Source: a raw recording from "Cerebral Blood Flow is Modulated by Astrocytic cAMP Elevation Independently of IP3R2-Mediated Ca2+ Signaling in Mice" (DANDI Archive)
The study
The authors ask whether raising cAMP in mouse cortical astrocytes, which wrap the brain's vessels, changes vessel diameter, and whether this needs calcium release through IP3R2. Blue light drives the cAMP-making enzyme bPAC in astrocytes.

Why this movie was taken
It is one of many recordings, from the control group for the bPAC mice; it was not selected for what it shows. Male, 12 weeks, ketamine-xylazine anaesthesia; the file's strain field names an Itpr2 line, but the caption says only control. Somatosensory cortex from above, one-photon macroscope. Albumin-mScarlet labels plasma, so surface vessels are bright. Left: fluorescence. Right: smoothed change from the first 18 s (grey none, white brighter, black dimmer; limits ±5%). Bright lines on both walls mean widening, dark lines narrowing, one of each movement. Blue light: 18.9-19.9 s; its camera leak may dim all vessels. Clip 0-119.2 s, 150 frames, about 0.8 s apart, each averaging 4 raw frames (231-830 of 1600). Sideways shifts corrected and broad brightness changes divided out; slow, even vessel brightening can come from background bleaching. No scale.

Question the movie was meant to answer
In a control mouse, do the surface vessels change in diameter or brightness around a 1 s blue-light pulse, and if so where and when?

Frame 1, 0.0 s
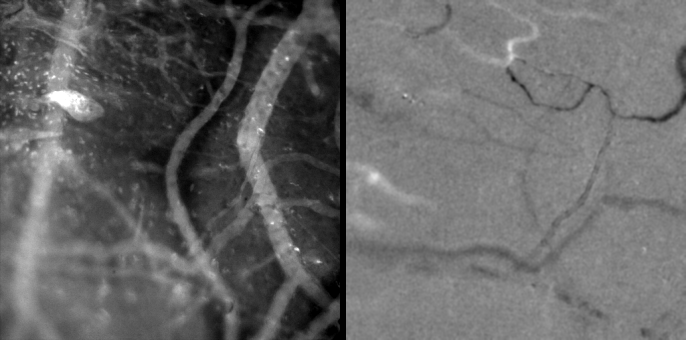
This is the living surface of the somatosensory cortex, where pial arteries feed the tissue and veins drain it. Smooth muscle in arterial walls sets diameter through its contractile tone. Astrocytes, unlabelled here, wrap the brain's vessels with endfeet and may influence that tone through cAMP and calcium released via IP3R2. Blue light would make cAMP in astrocytes carrying bPAC; this control presumably lacks it, so the pulse tests whether light alone, or spontaneous activity, moves the vessels.

Before any light, the vascular bed is already not at rest. Albumin-mScarlet fills the plasma of wide trunks and finer branches, yet the wide trunks hardly differ from their 18 s average, as expected if they are passive veins. One slim vessel crossing a wide trunk carries paired dark lines, one per wall, and its lumen is about 6% narrower than its own mean, so it is probably an arteriole whose smooth muscle is more contracted, as in slow vasomotion. The vessel below the transverse branch is dim too, but its walls are not resolved. Several other branches are dim or bright across the whole lumen, and one bright stretch abuts a dark one. A changing share of plasma and red cells could produce that without any change in tone.

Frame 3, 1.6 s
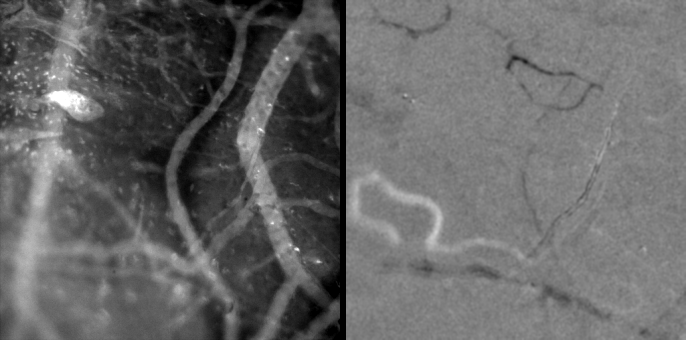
Blood of uneven plasma and red-cell content is passing through: the filled branches exchange states far too fast for slow vasomotion. Within 1.6 s, the branch curving to the field's edge has lost its dimming, first at its end near the small loop and then farther out. In that loop the strongest dimming has passed from one limb to the other, with changes respecting branch points.

Lower down, a brighter stretch lengthens from one frame to the next round a larger loop and enters the transverse branch, which then turns from dim to bright. Probably a plasma-rich, cell-poor stretch of blood is travelling there. A venule collecting tributaries would receive blood this way, although pial arterioles also join one another through anastomoses (PMC6026131).

The slim vessel keeps its paired dark lines beside the oblique branch, while fine bright streaks appear where it crosses the wide trunk. The vessel below the transverse branch also stays dim. Both have held this state while blood content in their neighbours changed, so lower diameter is likelier than unmixed streams. No light has been given, so all this is spontaneous.

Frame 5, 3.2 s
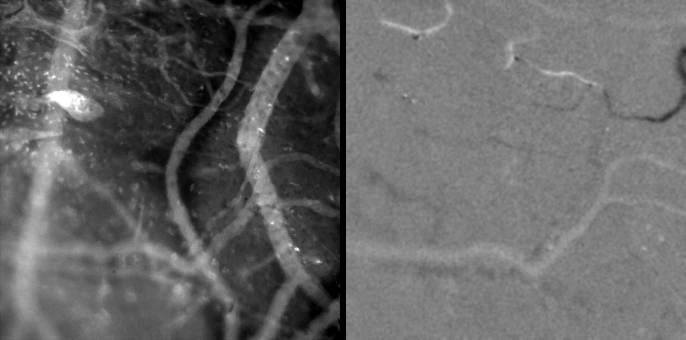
Blood of uneven plasma and red-cell content is being carried along these vessels, and now it can be followed. In the small upper loop, the dim stretch shifts over successive frames out of the limb and along the connecting branch to the field's edge, with a brighter stretch taking its place from behind. Each change fills the lumen as one line rather than marking its two walls, so this is probably transport of a cell-rich stretch followed by a plasma-rich one, not smooth muscle changing tone.

Lower down, the bright loop has returned to near its average. The extra plasma signal now occupies the transverse branch, the oblique branch and two branches beyond the wide trunk, and it fades by 3.2 s. This weakens my earlier venule reading: if flow runs that way, the vessel divides like an arteriole crossing a vein, but the front passes too fast to settle direction. The light pulse is still to come, so this is spontaneous.

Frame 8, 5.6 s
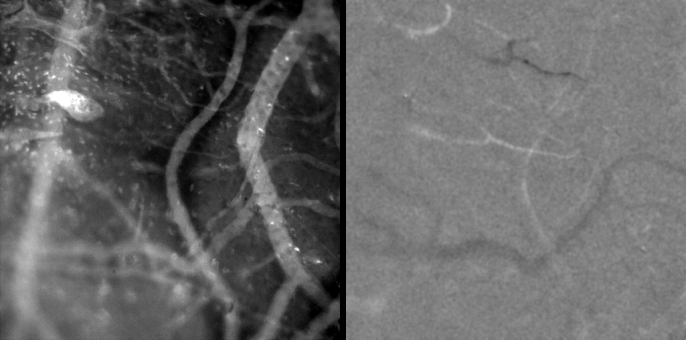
Blood of uneven cell content keeps flowing through, and this interval adds direction. In the small upper branch, a plasma-rich stretch fills the lumen by 4 s, then a dim, probably cell-rich one enters from the loop end and replaces it by 5.6 s. Dim, bright and dim again along one path within seconds fits transport far better than changing tone.

The transverse branch dims before the oblique branch's upper daughter beyond the wide trunk. That order favours flow toward the division, so this is probably an arteriole. At 4.8 s plasma-rich blood fills another slim vessel that meets the same junction, and a thin bright layer continues along one side of the otherwise dim oblique branch. Probably this is a second inflow whose blood stays unmixed beside the first.

The central trunk now carries a narrow plasma-rich thread whose tip advances toward the transverse branch's crossing. A thread this thin staying unmixed suggests laminar flow, probably tributary blood in a vein. No trunk shows clear paired wall lines. The slim arteriole and the vessel below the transverse branch have lost their early dimming, probably as they widen back to their average. No light has been given.

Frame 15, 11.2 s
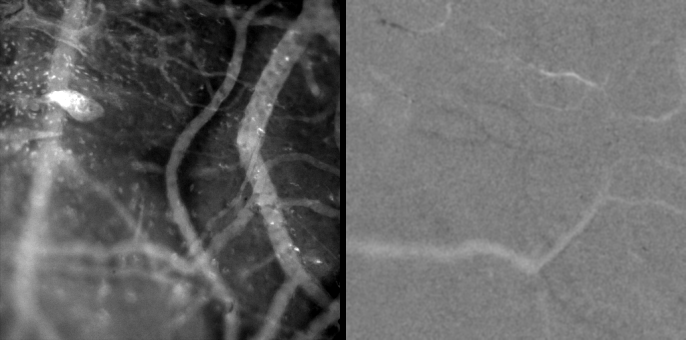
Two plasma-rich stretches now pass through the transverse branch, which strengthens the reading that blood flows toward its division. The first replaces the dim, probably cell-rich blood by 7.2 s. At 8 s the transverse branch is back near its average, while plasma-rich blood fills the other vessel meeting the junction, lies along one side of the oblique branch and brightens the lower daughter far more than the upper one. Probably this vessel is a second inflow whose stream stays unmixed and is passed mainly to one daughter. The second stretch appears in the transverse branch at 10.4 s and reaches the oblique branch by 11.2 s. Repeated parent-before-daughter order fits an arteriole feeding its branches, although joined inflows are also usual in veins.

The small upper branch alternates too: plasma-rich blood enters from the loop end behind dim blood at 6.4 s and again around 10.4 s. Uneven division of red cells at upstream branch points could supply these stretches.

The thread in the central trunk reaches the crossing by 6.4 s and is largely gone by 8 s, as passing venous tributary blood would be. No vessel shows sustained paired wall lines in this interval.

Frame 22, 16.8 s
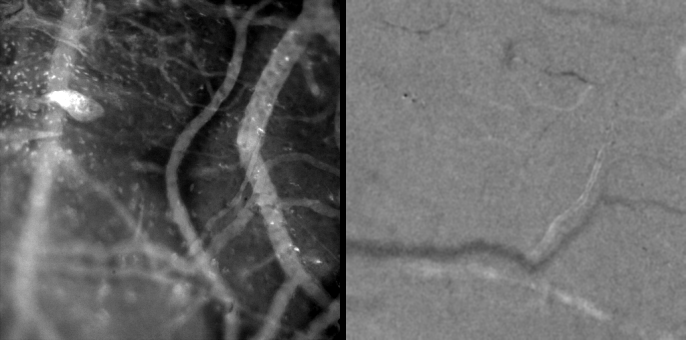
A slim vessel beside the oblique branch is now probably dilating, before any light. From about 15.2 s it carries bright lines on both walls up to where it crosses the wide trunk, and by 16 s its lumen is about 7% wider than its earlier average. A cell-rich or plasma-rich stretch would fill the lumen and pass, so this is probably an arteriole whose smooth muscle is relaxing, as in spontaneous vasomotion. The same vessel carried paired dark lines at 0 s, so it has gone from narrower to wider than average.

The vessel below the transverse branch and its continuation past the junction brighten over the same seconds, as they dimmed together with the slim arteriole at the start. They are probably parts of one arteriolar tree that dilates as a unit, although their walls are not resolved.

The transverse and oblique branches instead switch from bright to dim between 16.0 and 16.8 s across their lumens, as arriving cell-rich blood would cause. Paired dark threads in the central trunk at 12.8 s are gone by 14.4 s; passing streams are likelier than narrowing, but a change of about 1% cannot be excluded.

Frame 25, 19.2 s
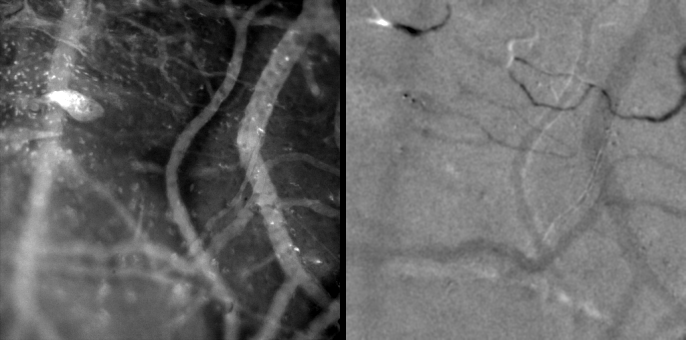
The surface vessels show no clear diameter response at light onset; cells and plasma keep being carried through. The cell-rich blood from the transverse branch reaches both daughters beyond the wide trunk by 17.6 s and then fades, again supporting flow toward the division.

In the small upper network, dim blood is already present at 18.4 s, before the pulse, where the loop meets the branch to the field's edge, and it is stronger near the loop than farther out. By 19.2 s strong dimming fills that branch to its outer end and the lower limb of the loop, while the upper limb changes little. This is probably more cell-rich blood running outward from the loop. Plasma-rich tributaries likewise brighten beside the central trunk at 18.4 s, and threads then extend along its edges, as in a vein collecting unmixed streams.

At 19.2 s the wide trunks dim across their whole lumens together. Light leaking into the camera lowers vessel contrast this way, so I would not call it constriction or altered blood content. The slim arteriole keeps bright lines on both walls, so its dilation began spontaneously and outlasts light onset.

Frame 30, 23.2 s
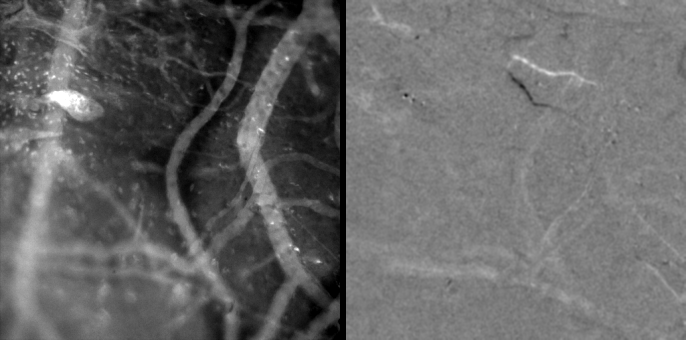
The wide trunks have mostly recovered by 20.0 s and fully by 20.8 s, which supports camera leak and argues against constriction. Some of the 19.2 s dimming in the transverse branch was probably leak too. That branch is near average at 20.0 s, then dims across its lumen with its daughters by 21.6 s. Its upstream end clears first at 22.4 s, then the whole path by 23.2 s. This repeats the transport seen before the pulse, so it is probably another cell-rich stretch, not a light response.

The upper central trunk carries faint bright lines along both edges until about 22.4 s and looks about 2% wider. Its tributaries are plasma-rich over the same seconds, having brightened at 18.4 s, so streams along both edges are the likelier cause, but a slight widening is not excluded.

In the upper loop, one limb turns plasma-rich from 20.8 s while the other stays dim. Such opposite contents beyond a shared branch point suggest uneven division of red cells.

The slim arteriole keeps bright lines on both walls, only a little weaker by 23.2 s. The dilation that began before the light therefore continues through it.

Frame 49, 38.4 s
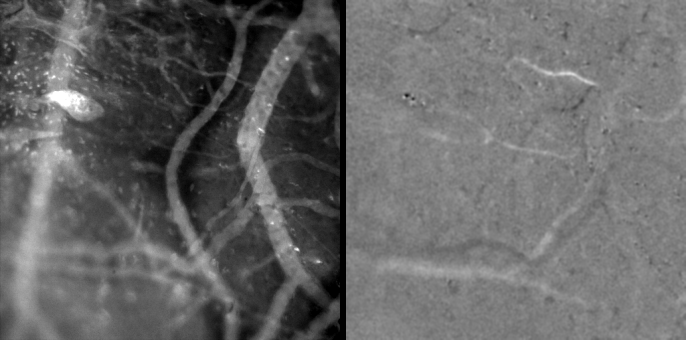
The blood keeps arriving in uneven portions, and the upper loop divides it unequally. Its upper limb stays plasma-rich from 23.2 to 38.4 s, only varying in strength, while the lower limb goes from dim to average and back to dim around 35-36 s. A single passing stretch would have cleared, so flow may be favouring plasma into the upper limb for now. Dilation of a vessel too thin to resolve its walls is an alternative, and its timing after the pulse does not establish a response to light.

The slim arteriole stays widened throughout, with its lumen about 2 to 5% above its early average and only small fluctuations in its wall lines. The vessel below the transverse branch likewise holds, but does not increase, the brightening it gained before the light. Tone in this tree is thus steady at a slightly relaxed level. The transverse branch itself alternates.

Two fine vessels converging toward a wide trunk fill with plasma at 28.0 s and clear by 30.4 s; one refills by 38.4 s. The wide trunks show no clear paired wall lines.

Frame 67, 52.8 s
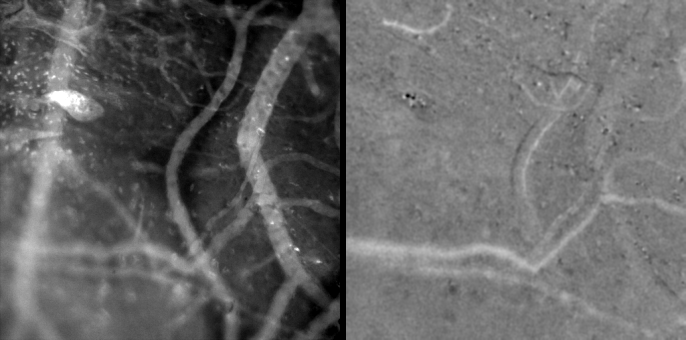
Blood composition still dominates what changes here, about 20 to 33 s after the pulse. The upper loop's plasma-rich limb stays bright through 43.2 s, turns abruptly cell-rich at 44.0 s while the branch to the field's edge turns plasma-rich, partly refills with plasma at 50.4 s and is dim near its end at 52.8 s. A switch within one frame fits intermittent division of red cells at a branch point better than dilation.

The transverse branch darkens by 50.4 s. A plasma-rich stretch then appears in it at 52.0 s, while the oblique branch and both daughters are still dim, and fills all of them at 52.8 s, consistent with flow toward the division. The vessel below it loses about a third of its brightness by 46.4 s and regains it by 51.2 s, and the slim arteriole's wall lines weaken and return with it, so tone is probably fluctuating in both together.

Plasma-bright tributaries join the central trunk, which carries a bright thread along one edge and a dark one along the other at 52.8 s, probably unmixed venous streams, although slight sideways movement could contribute. No wide trunk clearly changes diameter.

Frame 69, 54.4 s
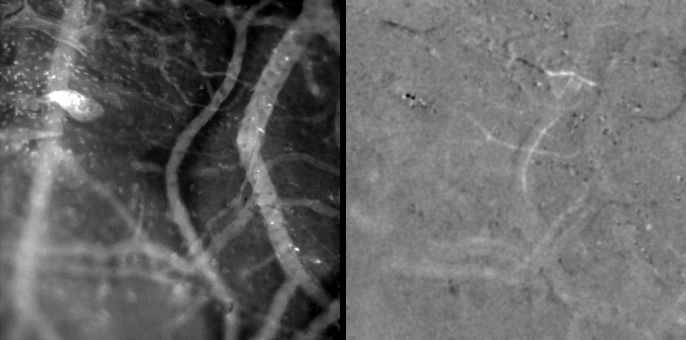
Another plasma-rich stretch clears the transverse branch and its division, which strengthens the arteriolar reading. By 53.6 s the transverse branch has lost most of its extra plasma signal, first at its upstream end, while the oblique branch and both daughters beyond the wide trunk still hold some. By 54.4 s the daughters are near or slightly below average. A lumen filling and emptying within about 2 s fits transported blood better than muscle relaxing. The slim arteriole keeps faint paired wall lines, so its tone may still be raising its diameter slightly.

In the fine vessels above, plasma-rich blood replaces dim blood beside the central trunk, while the curved upper branch switches from bright to dim. A slim branched vessel crossing the trunk also fills by 54.4 s. Within the trunk the dark thread fades but the bright one persists; sideways movement would probably weaken both together, so unmixed venous streams become likelier. The wide trunks show no paired wall lines.

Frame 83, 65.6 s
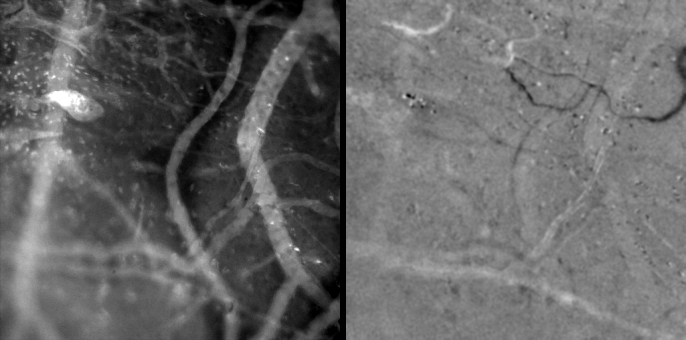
The central trunk probably takes its streams from the fine vessels above, which makes the venous reading firmer. While those tributaries carry plasma-rich blood, through about 58.4 s, the trunk holds a bright thread along one edge. By 65.6 s they are dim, probably cell-rich, and that thread is weaker. A faint dark line now lies along the opposite edge, where slight sideways movement may contribute.

In the branch to the field's edge, cell-rich blood appears at 58.4 s, fills it by 60.0 s and clears first at the end near the loop, at 60.8 s, with the outer end last. Blood therefore runs outward from the loop to the edge. The lower limb is less clear: it dims from its junction end but clears from its far end, so flow there may vary or receive another, unseen branch.

The transverse branch is cell-rich at 57.6-58.4 s and plasma-rich by 61.6 s, with its daughters following. The slim arteriole shows clear bright lines on both walls at 65.6 s, having widened slowly since about 54 s to about 6-7% above its early average. The vessel below the transverse branch brightens with it; its walls remain unresolved. The wide trunks show no clear diameter change.

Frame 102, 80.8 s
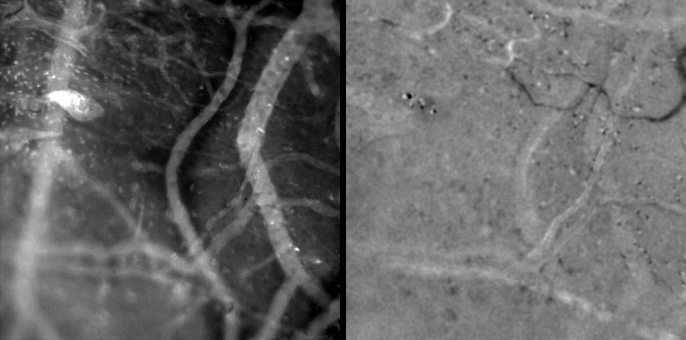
The slim arteriole's tone is probably still fluctuating around a relaxed level. Its paired bright walls strengthen to 70.4 s, when the lumen is about 9% above its early average, weaken somewhat by 76.0 s and partly return by 80.8 s. The vessel below the transverse branch weakens and recovers at the same time. Shared smooth-muscle tone would explain this, although changing blood content could contribute in the second vessel, whose walls remain unresolved. The same arteriole had dilated before the light, so this looks like spontaneous vasomotion rather than a delayed response.

In the upper loop, plasma-rich blood is concentrated toward the far end of the upper limb at 76.0 s and spreads along it by 76.8 s, as flow from that end would do. Dim, probably cell-rich blood occupies the branch to the edge by 77.6-78.4 s and the lower limb and near part of the upper limb by 80.0-80.8 s, so the loop's two limbs do not deliver it in a simple order.

The central trunk's bright thread along one edge strengthens by 70.4 s and persists, as venous streams would. Dark lines along the other wide trunk at 73.6-76.0 s are one-sided, arguing against a clear diameter change.

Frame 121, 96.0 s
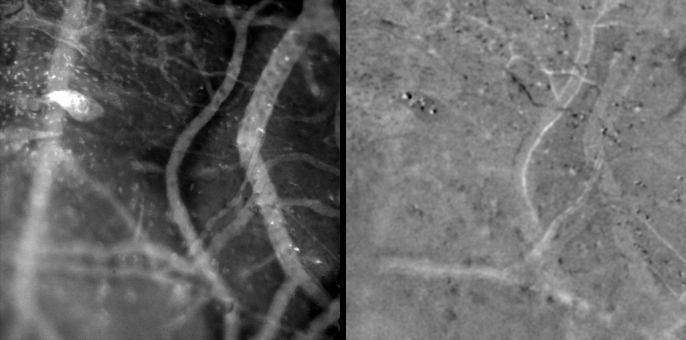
Flow in the upper loop again looks outward to the field's edge. The loop loses most of its dimming by 83.2 s, while the branch to the edge holds its cell-rich blood longest. Plasma-rich blood then fills the upper limb, strongest to 91.2 s, and clears from the far end first by 92.8-93.6 s; by 96.0 s cell-rich blood is entering the lower limb there. At that moment the edge branch has cleared near the loop but is still dim farther out, as outward transport requires.

The central trunk's bright thread strengthens by 96.0 s. Unmixed venous streams remain likely, but a dark line now lies on the opposite wall, so slight sideways movement may contribute. Faint paired bright lines farther up, with about 2-3% more apparent width, accompany plasma-rich tributaries and could be two streams or a slight widening.

The transverse branch and its division fill at 91.2 s and fade by 96.0 s. The slim arteriole's paired bright walls weaken around 91.2-93.6 s and partly return, as fluctuating tone would produce.

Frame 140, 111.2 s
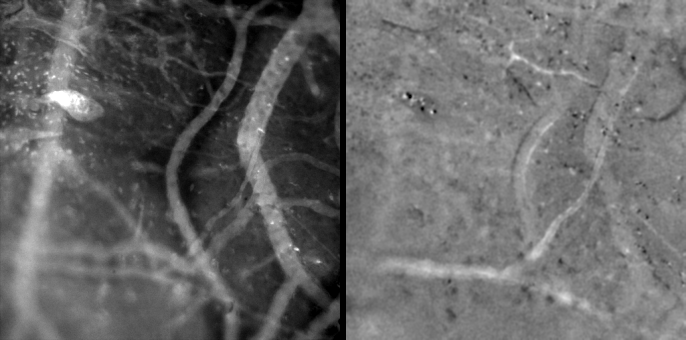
The slim arteriole has probably dilated further, as its smooth muscle tone keeps fluctuating more than 80 s after the pulse. Its walls show weak bright lines at 98.4 s, then a clear pair with a darker core from 104.0 to 108.8 s, continuing along the wide trunk it crosses and still present at 111.2 s, when the lumen is about 11% above its early average. Having dilated before the light too, it fits spontaneous vasomotion better than a delayed response. The vessel below the transverse branch brightens alongside it, although background bleaching may add to so slow a rise.

Meanwhile plasma-rich blood fills the transverse branch from 97.6 s and its daughters by 98.4 s, and again more weakly at 105.6-106.4 s, clearing within about 2 s each time.

In the upper loop, the lower limb is dim at 96.0 s. Cell-rich blood enters the edge branch at its loop end at 97.6 s, reaches its outer end by 98.4 s and lingers there at 100.8 s, so flow is outward, although the upper limb stays plasma-rich. The central trunk's bright thread weakens as its tributaries clear, as venous streams would; its later one-sided dark line does not indicate a diameter change.

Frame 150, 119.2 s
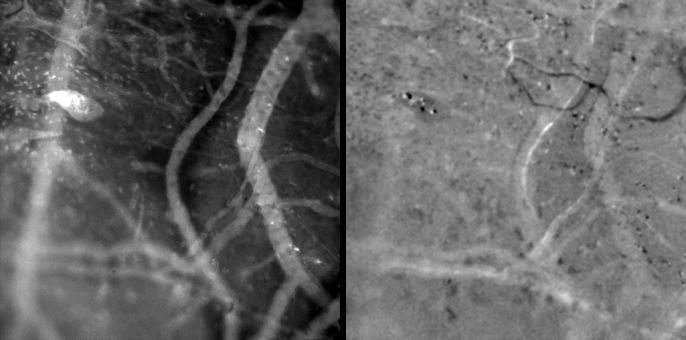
The upper loop still discharges outward through the branch to the field's edge. Dim, probably cell-rich blood fills that branch at 116.8 s; by 117.6 s its end near the loop has largely cleared while its outer end is still dim. At 118.4 s the loop end dims again while the rest is clear, and by 119.2 s cell-rich blood fills the whole branch. Both limbs are dim at 119.2 s too, leaving plasma-rich blood only at the loop's far end, where a new stretch is probably entering.

Fine tributaries brighten where they meet the central trunk as its one-sided thread strengthens to 115.2 s, again fitting unmixed venous streams. A slim crossing vessel fills with plasma only briefly, at 117.6 s.

The slim arteriole's paired bright walls fade slightly toward 119.2 s, probably as its smooth muscle regains some tone, but it remains about 8% wider than its early average. Over the whole recording, its widening began before the pulse, and no wide trunk clearly changes diameter with the light.

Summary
Surface arteries deliver blood to this cortex and veins drain it, with arterial muscle setting diameter. Labelled albumin marks plasma, so a lumen dims when red cells crowd it. Most changes here were probably blood of uneven cell content moving through. The transverse branch and its daughters alternated between dim and bright within seconds, before the pulse (filling to 11.2 s, cell-rich at 16.8 s) and long after it (52.8, 91.2 s). The daughters followed the transverse branch by about 0.4-0.6 s on average, so blood ran toward the division. That fits an arteriole, though other vessels appear to join it and its width stayed within about 2%, so a vein is not excluded. In the fine upper loop, blood left outward through the branch to the field's edge, taking about 0.7 s along it. The central trunk carried narrow threads that generally followed its tributaries' content, as a vein would.

One slim vessel probably changed diameter. It showed paired dark lines at 0 s (about 6% narrow), paired bright lines from 15.2 s (about 7-8% wide), then stayed mostly wider, fluctuating, and reached about 11% near 110 s. The vessel below the transverse branch changed with it. This fits one arteriolar tree with slowly varying muscle tone.

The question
The movie answers this partly. I saw no clear diameter change tied to the pulse. At 19.2 s the wide trunks dimmed together, recovering by 20.8 s, which fits light leaking into the camera. The slim arteriole had already widened at 15.2-16.8 s, stayed widened through the pulse and widened further later. The upper central trunk looked about 2% wider at 19.2-21.6 s, but its tributaries had turned plasma-rich at 18.4 s and the same pattern returned near 56 and 96 s, so streams along its edges are likelier than a response. Brightness changes in the transverse branch and upper loop occurred both before and after the light. A small, delayed effect cannot be excluded: this is one pulse, with an 18 s baseline in which the arteriole was itself changing, and bleaching may add to late, even brightening. The movie cannot test cAMP or IP3R2.

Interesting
First, the upper loop's limbs often held opposite contents (23.2, 38.4 s). Red cells divide unevenly at diverging branch points in model networks, which affects oxygen delivery (PMC6941945), so neighbours here may differ too. I am fairly sure of the differing contents and of outward flow in the edge branch, less of direction within the lower limb. Labelled red cells imaged at high speed would show both.

Second, streams seem to stay unmixed. One side of the oblique branch and the lower daughter followed a second vessel meeting the junction, while the other side and the upper daughter followed the transverse branch (8.0 s). Threads in the central trunk (52.8, 119.2 s) may be similar, although sideways movement may contribute there. I am confident of the side-by-side contents, less that the second vessel is an inflow. Line scans with separate plasma and red-cell labels would decide it.

Third, the slim arteriole and the vessel below rose and fell together while the adjoining transverse branch kept its width, suggesting tone shared along one tree. In anaesthetised rats, vasomotion is driven by the arterial tree (PMC12715225). I am moderately confident, because the second vessel's walls were unresolved. Longer light-free recordings combining smooth-muscle calcium with direct diameter measurements could test it.

